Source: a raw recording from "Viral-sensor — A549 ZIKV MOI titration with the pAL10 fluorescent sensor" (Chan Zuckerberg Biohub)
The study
Live A549 human lung adenocarcinoma cells carrying the pAL10 fluorescent Zika-virus sensor were imaged on a Dragonfly confocal: one uninfected control well (03) and Zika virus at MOI 5 (04), 1 (05) and 0.2 (06), 16 fields each. From general knowledge, not the record, such sensors are anchored in the endoplasmic reticulum and move into the nucleus once cut by the viral protease.

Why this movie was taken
It is one field of the MOI 5 well, part of a viral-sensor timelapse collection, not chosen for what it shows. Left: sensor fluorescence (white), a projection that may not span the full cell depth, gamma 0.7; the brightest parts can saturate. Right: label-free phase, one plane, same field. 100 frames, 30 min apart, 0 to 49.5 h after the first frame; time since infection is not recorded. 0.412 µm per pixel, about 211 µm per panel. Contrast is fixed; bleaching, drift and focus are uncorrected. Fields of one well can overlap and are not independent replicates.

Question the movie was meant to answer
In a well given Zika virus at MOI 5, do the sensor's brightness and location within cells, and the cells' appearance, change over time, and if so when and in which cells?

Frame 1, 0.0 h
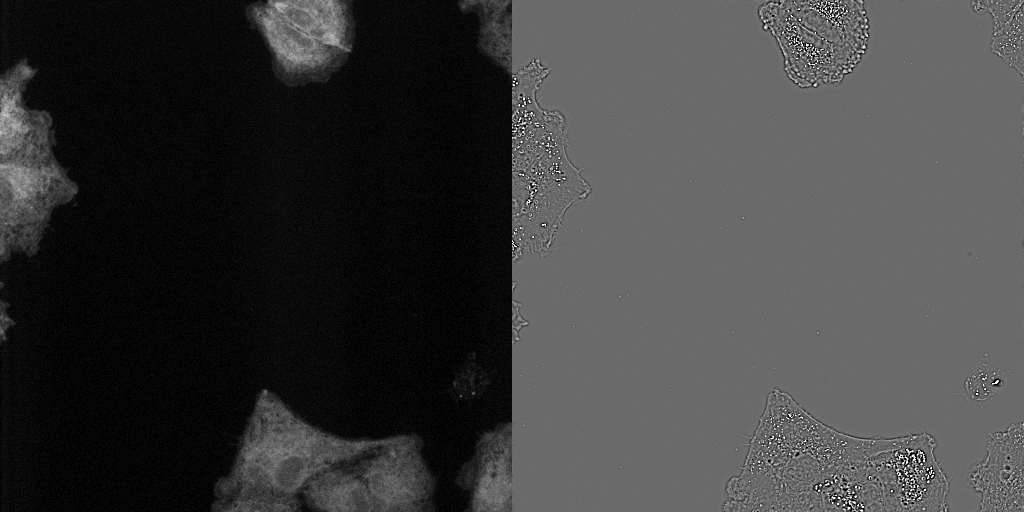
These A549 lung epithelial cells carry the Zika sensor, which in designs of this kind is held on the endoplasmic reticulum (ER) by a membrane anchor. Zika virus translates its genome at that same membrane as one polyprotein, which the viral NS2B-NS3 protease and host enzymes cut into working proteins. If the protease also cuts the sensor, the freed fluorescent part should enter the nucleus, so nuclear signal would report active viral translation inside that cell. At MOI 5 most cells should receive virus, though they need not respond together.

For now, the sensor looks uncleaved. It fills the cytoplasm out to the thin margins, with a fine mesh pierced by small dark holes, probably vesicles or other organelles that exclude the ER. The nucleus of a cell in the lower group stands out as a dimmer oval, so no strong nuclear accumulation is evident there. Brightness differs moderately between cells, probably reflecting expression level and thickness.

The cells are sparse, flat and attached, with ruffled or pointed edges and refractile granules clustered around nuclei, probably lipid droplets or endolysosomes. One small, granular, weakly fluorescent body is probably a dying cell or remnant. Without a known infection time, this frame cannot show that cells are still uninfected.

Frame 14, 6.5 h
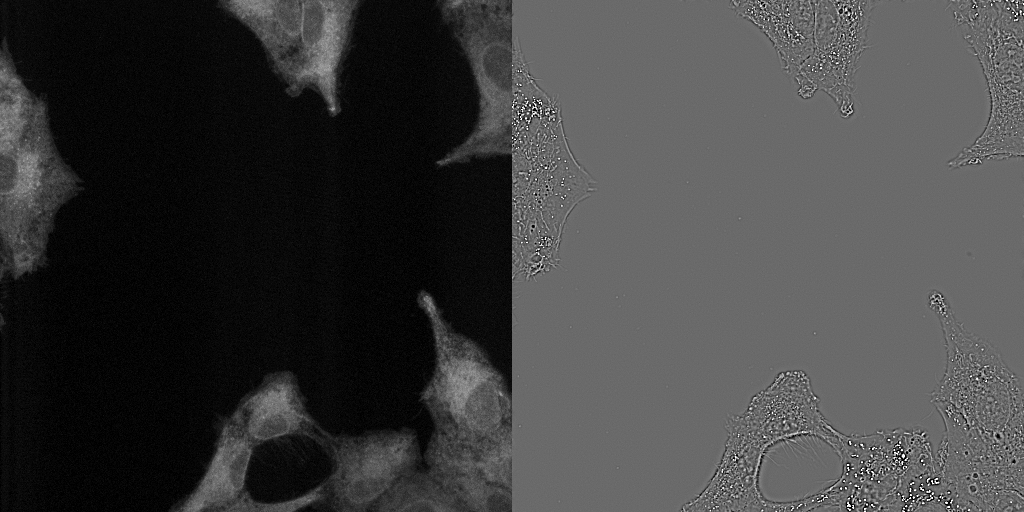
The cells are crawling and dividing without visible nuclear release of the sensor. Nuclei remain dimmer ovals in the cells where they can be seen, several outlined by a brighter rim. That rim fits an ER-anchored sensor, because the outer nuclear membrane is continuous with the ER. Protease activity is therefore absent, too low to register, or not yet established. A lag is expected, since incoming genomes must first be translated and replicated, but the infection clock is unknown.

In the lower group, a spread cell goes through mitosis. It still has a dim oval nucleus at 4.5 h, rounds up by 5 h inside a halo of retraction fibres, with a dark central patch that is probably condensed chromosomes excluding the sensor, and is replaced by two smaller cells at 5.5 h. A gap opens beside the new pair and then widens. Its smooth concave edges and fine spanning strands suggest the smaller daughters and their neighbour pulling apart under tension. Division and ordinary migration explain this; neither daughter shows nuclear release.

A cell at the lower right moves in and draws out a long, narrow process past the granular remnant, which is gone by 4.5 h; it may have been engulfed or swept off. No attached cell lyses.

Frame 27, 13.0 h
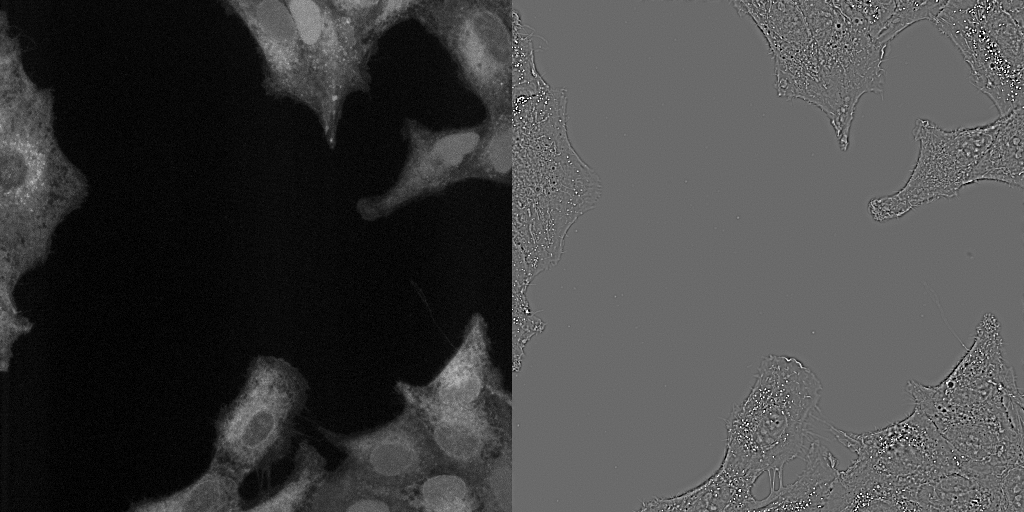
The first cells now appear to be cleaving the sensor, so viral protease is probably active in them. In one cell of the upper group, the nucleus is not clearly brighter than its cytoplasm at 11 h but is smooth and bright by 12 h. A cell that entered at the right also has a nucleus brighter than its cytoplasm by 12 h, as does one at the lower edge by 13 h. Freed fluorescent fragment imported into the nucleus would produce this reversal; greater cell thickness could brighten a cell but would not by itself favour the nucleus.

The response is uneven: the left cell and the lower cell nearest the gap keep dim nuclei, the latter with a bright rim, so they are uninfected, slower or below detection.

Responding cells remain spread and motile, so release precedes any visible damage. The cell with the long process rounds up completely at 9.5 h on a fan of retraction fibres and by 10 h has respread as a smaller, polygonal cell; it has probably divided, with overlap hiding the second daughter. It then regrows a process along nearly the same line and withdraws it by 13 h, leaving a thin thread. The lower gap closes and reopens, supporting ordinary migration.

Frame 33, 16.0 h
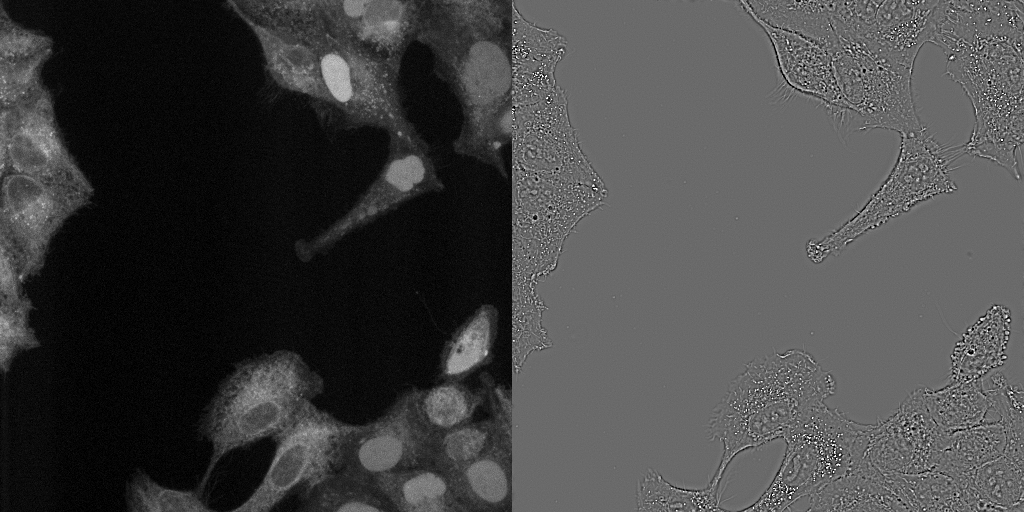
Sensor release is deepening in cells that had already responded and spreading to others. In the upper-group responder the nucleus brightens by more than half between 12 and 16 h while its cytoplasm dims, supporting cleavage and import over simple thickening. In the cell from the right the nucleus also brightens by about half, with no clear cytoplasmic loss. A lower-group cell left of the dividing pair has joined them, its nucleus now clearly brighter than its cytoplasm. Both earlier responders show bright cytoplasmic spots, perhaps clustered ER membrane or uncleaved sensor.

Cells at different stages of release still cycle. The upper-left cell's nucleus brightens from 13 to 15 h, but by 16 h that signal has dispersed around a dark central patch as the cell contracts on retraction fibres, probably mitotic envelope breakdown. The left cell, without clear release, rounds up at 13.5 h, and two cells with dim nuclei occupy its place by 14 h. The lower-right cell rounds up at 15.5 h, its interior crossed by dark bands, probably chromosomes; two small cells follow at 16 h, most likely daughters.

Beside them, the cell that had extended the long process retracts into a compact, very bright spindle by 15.5 h. Thickening inflates its brightness, though its nucleus looked bright at 15 h. Release, early infection damage or mitotic rounding could all contribute; lysis is not seen.

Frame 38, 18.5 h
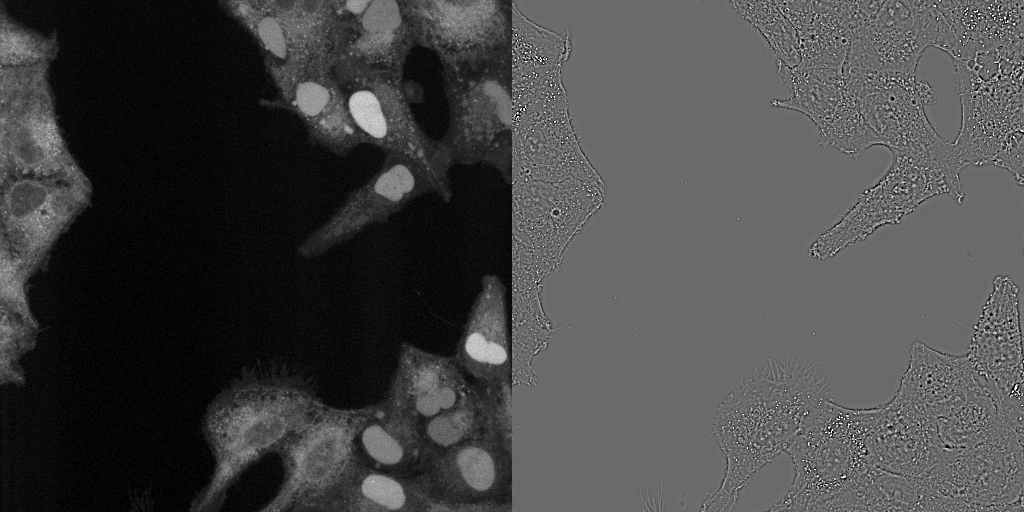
Responding cells regain bright nuclei as soon as they finish dividing. The upper-left cell, already in mitosis at 16 h with its earlier nuclear signal dispersed, becomes two rounded, probably sister cells at 16.5 h. Both respread by 17 h, and by 18.5 h their nuclei are at least as bright as the parent's before division. The lower-right pair, whose parent had no clear release, also gains nuclei brighter than cytoplasm. Mitosis opens the nuclear envelope, but that alone should not trap intact, ER-anchored sensor in the nucleus, and the left pair stayed dim after dividing. Re-import of already freed fragment fits the first pair, and rising protease activity the second.

The compact spindle cell recovers its spread shape from 16.5 h and its nucleus becomes intensely bright, so release explains that cell better than early lysis. Its nucleus is now curved and lobed, perhaps indented by a perinuclear ER mass; in Zika-infected A549 cells replication vesicles and modified ER do gather on one side of the nucleus [PMC13288479].

The left group and two lower-left cells still lack clear nuclear excess. Large rounded outlines emerge in an upper-right cell by 18 h, possibly vacuoles.

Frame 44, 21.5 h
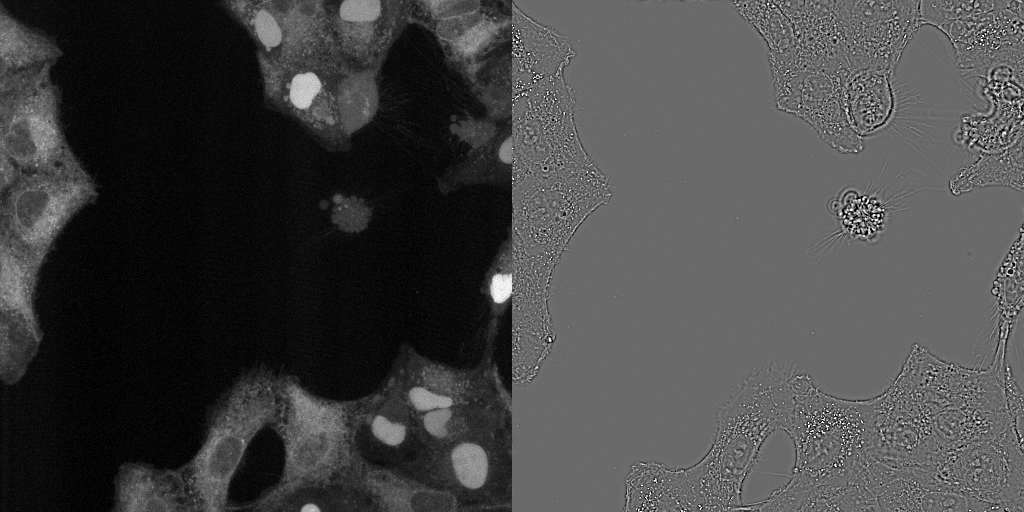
Two strong responders have probably entered mitosis, while a third contracts as if dying. The upper-group responder and its right neighbour keep bright nuclei through 20 h, but by 20.5 h fluorescence fills each whole cell, and by 21 h both have rounded up on retraction fibres. Envelope breakdown at mitosis, letting freed fragment flow back out, fits this abrupt, coordinated change better than reversal of cleavage or death. The right one, which carries large vacuoles with it as it rounds, splits into two blebbing bodies by 21.5 h; blebbing is common as daughters separate, so cytokinesis is likelier than collapse. The other is still rounded.

The elongated cell follows another order: still spread with a bright nucleus at 20.5 h, by 21 h it is a shrunken, blebbing body with a compact bright nucleus, which fades by 21.5 h. This resembles apoptosis, though caspase activity is not measured and its fate is open.

The lower-right spindle narrows and its nucleus is briefly creased, but it retains its intense nuclear signal, while an upper-group survivor's nucleus brightens. Left and lower-left cells with dim nuclei remain spread.

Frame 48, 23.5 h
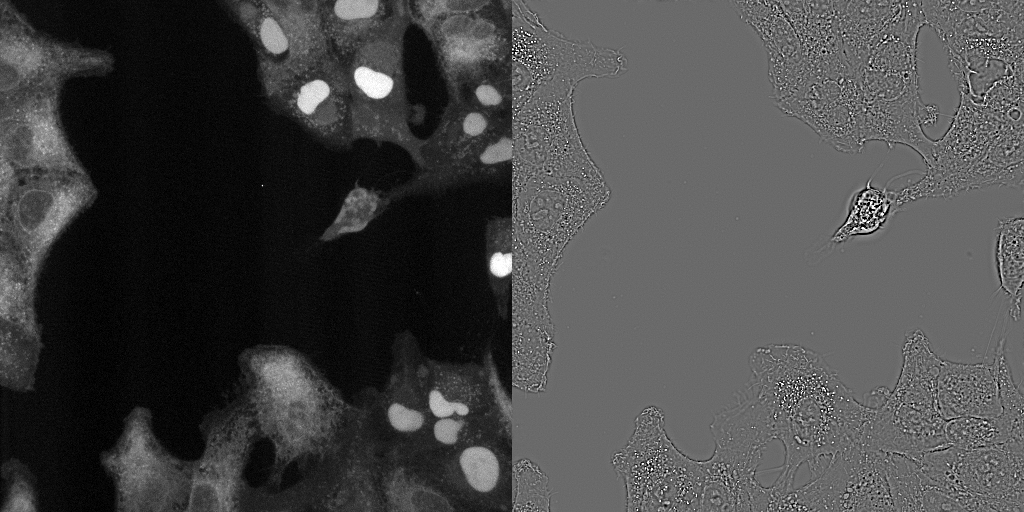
Both rounded upper responders complete division, showing that strong sensor release does not block mitosis. The upper-group cell separates into two rounded bodies by 22 h, which respread with ragged edges by 22.5 h. Only its upper half regains a nucleus, modestly bright at 22.5 h and intense by 23 h; the lower half shows only diffuse signal, so that daughter's nucleus is missing, out of the imaged depth or failing to import. Its right neighbour's halves flatten by 22 h with a narrow gap between them, and two small daughter nuclei brighten there from 22.5 h. This speed fits freed fragment being re-imported through rebuilt envelopes.

The elongated cell also did not finish dying: by 22 h its blebbing body has extended a long process. It stays shrunken, lacks a bright nucleus and becomes mottled with dark holes, perhaps vacuoles, so it is probably damaged, with its fate open.

In the lower group, one responder's lobed nucleus pinches to a narrow neck by 23 h, suggesting further deformation. Its left neighbour keeps a dim nucleus and advances, still unresponsive.

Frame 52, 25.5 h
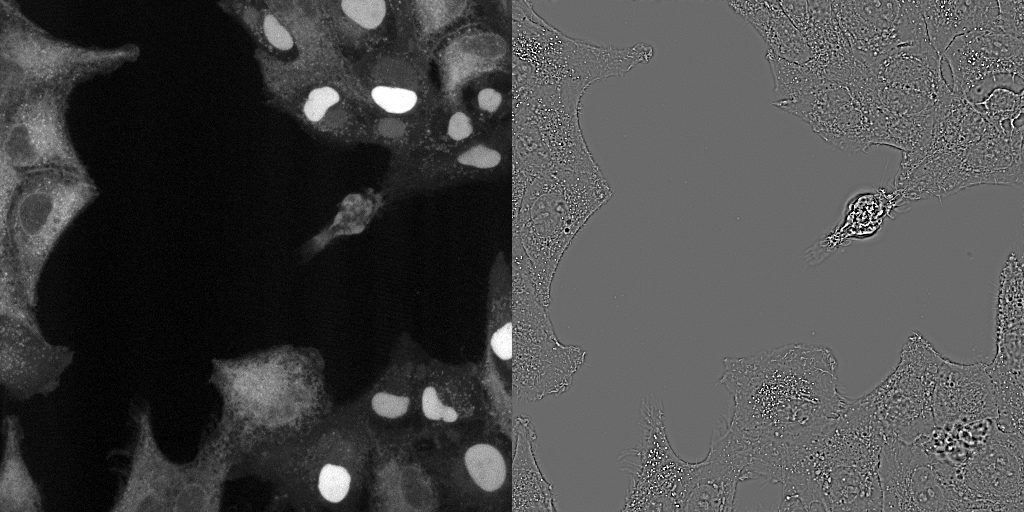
Infected cells are now building compact perinuclear masses, and one responder in the lower-right group is probably dying. In the upper group, a dim, smooth round body already sits in the hollow of a lobed bright nucleus, ringed by spots, and a broader dim area lies against the most intense nucleus by 25.5 h. Each could be reorganised ER or a viral replication compartment; Zika is known to concentrate ER into large perinuclear compartments [PMC10754076]. This strengthens my earlier guess that such a mass indents nuclei. On the other side of the most intense nucleus, where its sister lay after division, a smaller round body appears at 24.5 h and sharpens, still less than a quarter as bright as that nucleus. It may be the sister's small, poorly importing nucleus or another mass.

The lower-right responder keeps its nuclear signal until 24.5 h. Its nucleus shrinks to small pieces by 25 h and its signal is gone by 25.5 h, as coarse vesicles fill the area in phase. Vacuolation with loss of the freed fragment fits death better than mitosis, since no rounding is seen.

A bright-nucleus cell crawls in from below, and the lower gap closes, so responders remain motile. The mottled shrunken cell stays attached, while left-group cells keep dim nuclei.

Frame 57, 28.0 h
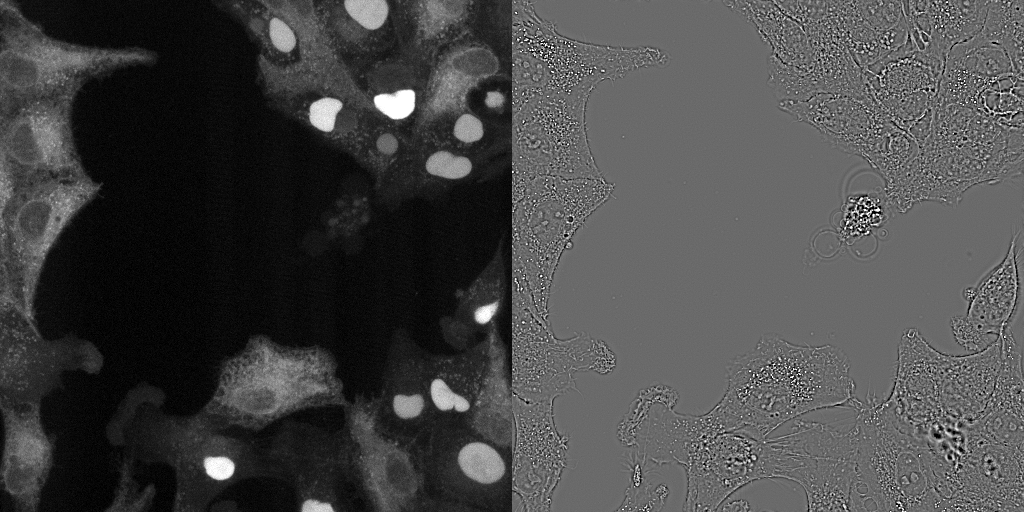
The shrunken, mottled cell between the upper and lower groups has now died, settling its open fate. It holds its shape and process through 27 h, but by 27.5 h most sensor signal is gone and thin-walled balloons surround a granular core. Such abrupt loss with ballooning fits plasma-membrane rupture and leakage, a lytic end after slow damage.

Another cell, in the upper right, is being taken over by vacuoles: large clear compartments ring its nucleus, which shrinks into a small star-shaped body by 28 h. Zika causes swelling of ER-derived vacuoles in other cell types, and that may be happening here. The most intense nucleus becomes notched on the side facing a dim round mass, supporting indentation by such masses.

Damage is not uniform. A lower responder keeps its bright nucleus while crawling forward behind a broad lamellipodium. The neighbouring reticulated cell and the left group still show dim nuclei, so release remains absent or undetected there.

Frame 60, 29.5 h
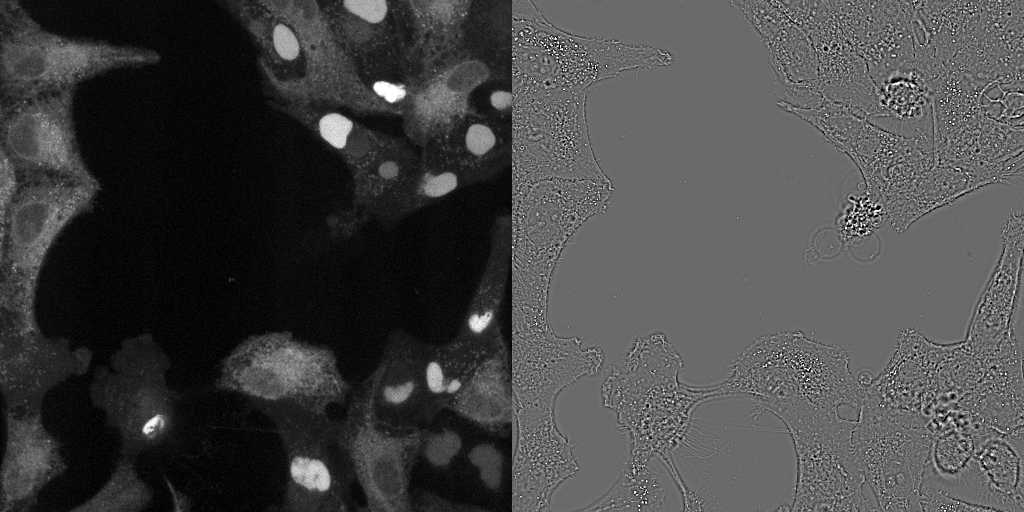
One strong responder is probably dying, while in others nuclear deformation or loss of nuclear signal comes without cell death. The most intense upper nucleus holds until 29 h, then shrinks, turns irregular and dims by 29.5 h as the rounded perinuclear area contracts into a granular ball; that cell is probably dying.

The forward-crawling lower cell peels from its neighbours by 28.5 h, leaving retraction fibres, and contracts with a beaded, blebbing edge at 29 h. At 29.5 h its nucleus appears as a small body crossed by dark streaks, yet the cell has already spread a lamellipodium again. Folding as the cell contracts is likelier than collapse, because a lower neighbour's nucleus is also crossed by dark bands from 28.5 h while that cell stays spread; nuclear damage remains possible.

The large bright nucleus at lower right behaves differently: its signal fills the cell at 29 h, and two rounded, evenly dim bodies follow at 29.5 h. Division, with freed fragment released by envelope breakdown, fits best, though ballooning death remains possible.

The upper-right vacuolated cell's star-shaped nucleus becomes a smoother oval again, so that shrinkage was not terminal. The reticulated cell and left group still show no release.

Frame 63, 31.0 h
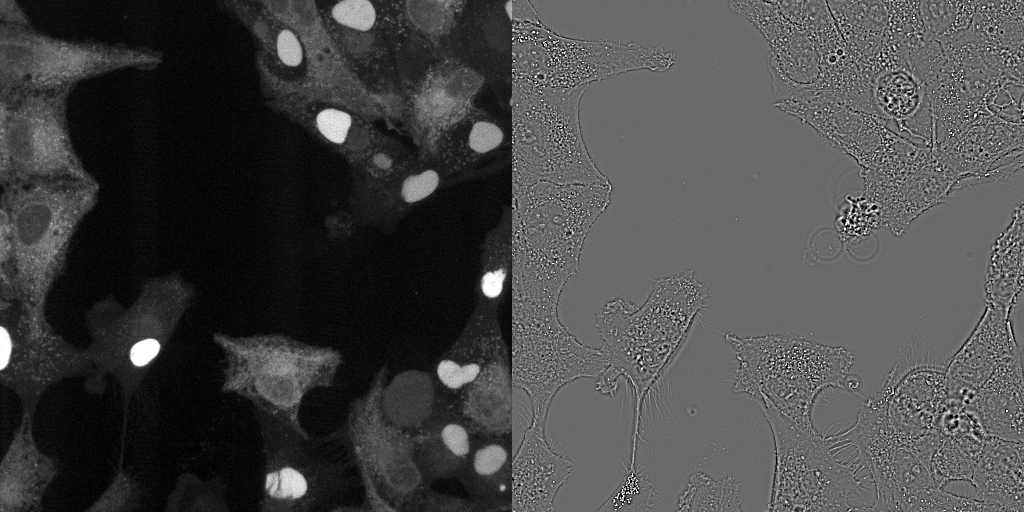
Some cells recover or divide while one dies, so shrinkage or loss of nuclear sensor does not by itself mean death. The lower crawler's streaked nucleus is a smooth, intensely bright oval again by 30 h, and the cell then elongates and crawls on. Its nucleus folded as the cell contracted, with the envelope still retaining freed fragment. The lower responder's banded nucleus likewise fills out by 30 h, then is crossed by dark bands again at 31 h, as expected of repeated wrinkling.

The upper cell did die: its nucleus breaks into small pieces by 30.5 h and vanishes by 31 h, leaving a round granular body.

The two dim bodies at lower right regain bright nuclei from 30 h and respread, supporting division and re-import. A neighbouring responder's nuclear signal fills its cell by 30.5 h as it rounds, probably entering mitosis itself.

A bright nucleus enters at the left edge, so responders exist there too. The reticulated cell, with its dim, rimmed nucleus, retracts from its neighbours but still shows no release.

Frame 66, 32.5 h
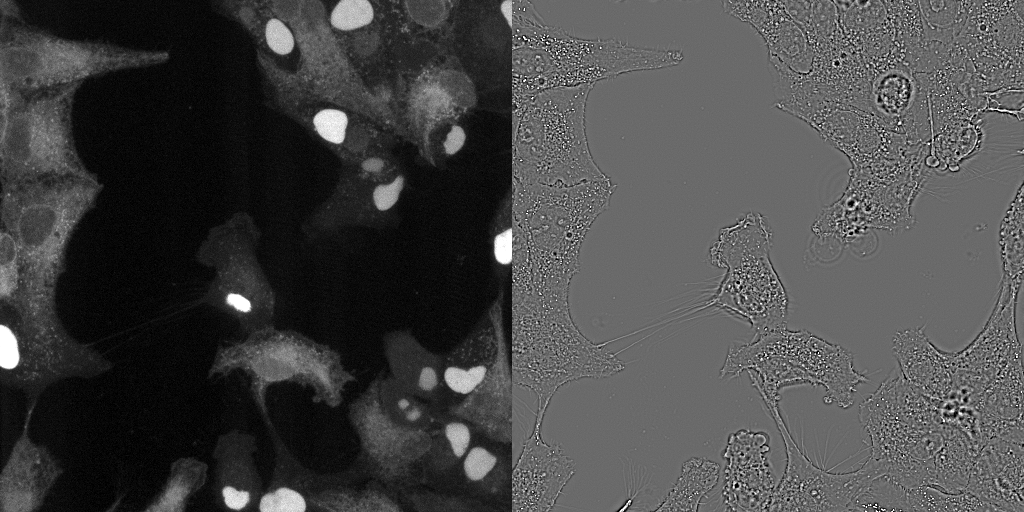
The responder that rounded at lower right completes mitosis, probably with irregular rebuilding of one daughter's nucleus. It is still round at 31.5 h. By 32 h it has flattened into two halves divided by a dark line, the upper with a faint nucleus just filling; by 32.5 h that half has one small bright nucleus and the other has two smaller bright bodies. Re-import into rebuilt envelopes fits. The pair of bodies could be micronuclei, or one nucleus still assembling from separate parts.

The crawler releases its rear tail and travels about 45 µm in 1.5 h, drawing fibres from the left group. Its nucleus becomes smaller and intensely bright as the cell narrows at 32.5 h, probably another reversible compression. The lower responder's nucleus keeps a dark crease through 32 h and is nearly smooth at 32.5 h, again suggesting wrinkling.

In the upper right, a responder contracts abruptly by 32.5 h, its nucleus notched and its edge refractile; its fate is open. The reticulated cell migrates behind a broad lamella with a thinning tail, and like the left group still shows no clear release.

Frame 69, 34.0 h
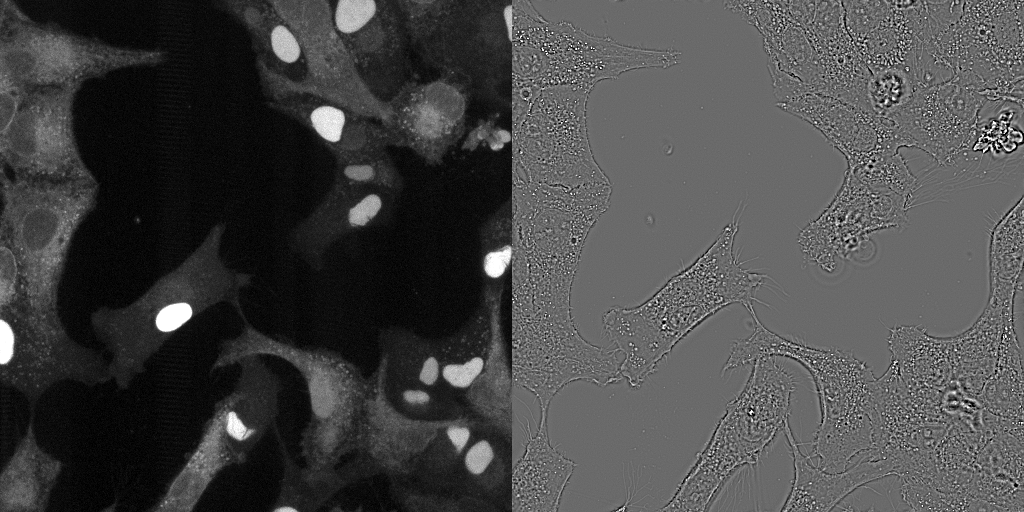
A late responder has probably begun cleaving the sensor: the reticulated cell's nucleus, barely distinct at 32.5 h, becomes a smooth oval clearly brighter than most of its cytoplasm by 33.5–34 h. Its release is still weak, and it keeps migrating, so infection, or protease build-up, is far from synchronous. The left group still shows dim, rimmed nuclei.

The contracted upper-right responder dies: its nuclear signal is gone by 33 h as the edge blebs, and by 33.5 h a cluster of granular blebs remains, resembling apoptosis.

The crawler's nucleus swells back into a smooth, intense oval by 33 h, confirming reversible compression, and the cell turns back toward the left group. Below it, another responder's nucleus becomes creased and crescent-shaped as it squeezes up beside a spindle cell.

In the lower-right daughter with two small bodies, these join into one elongated nucleus by 33.5–34 h, similar in size to its sister's. Delayed assembly of a single nucleus therefore fits better than persistent micronuclei.

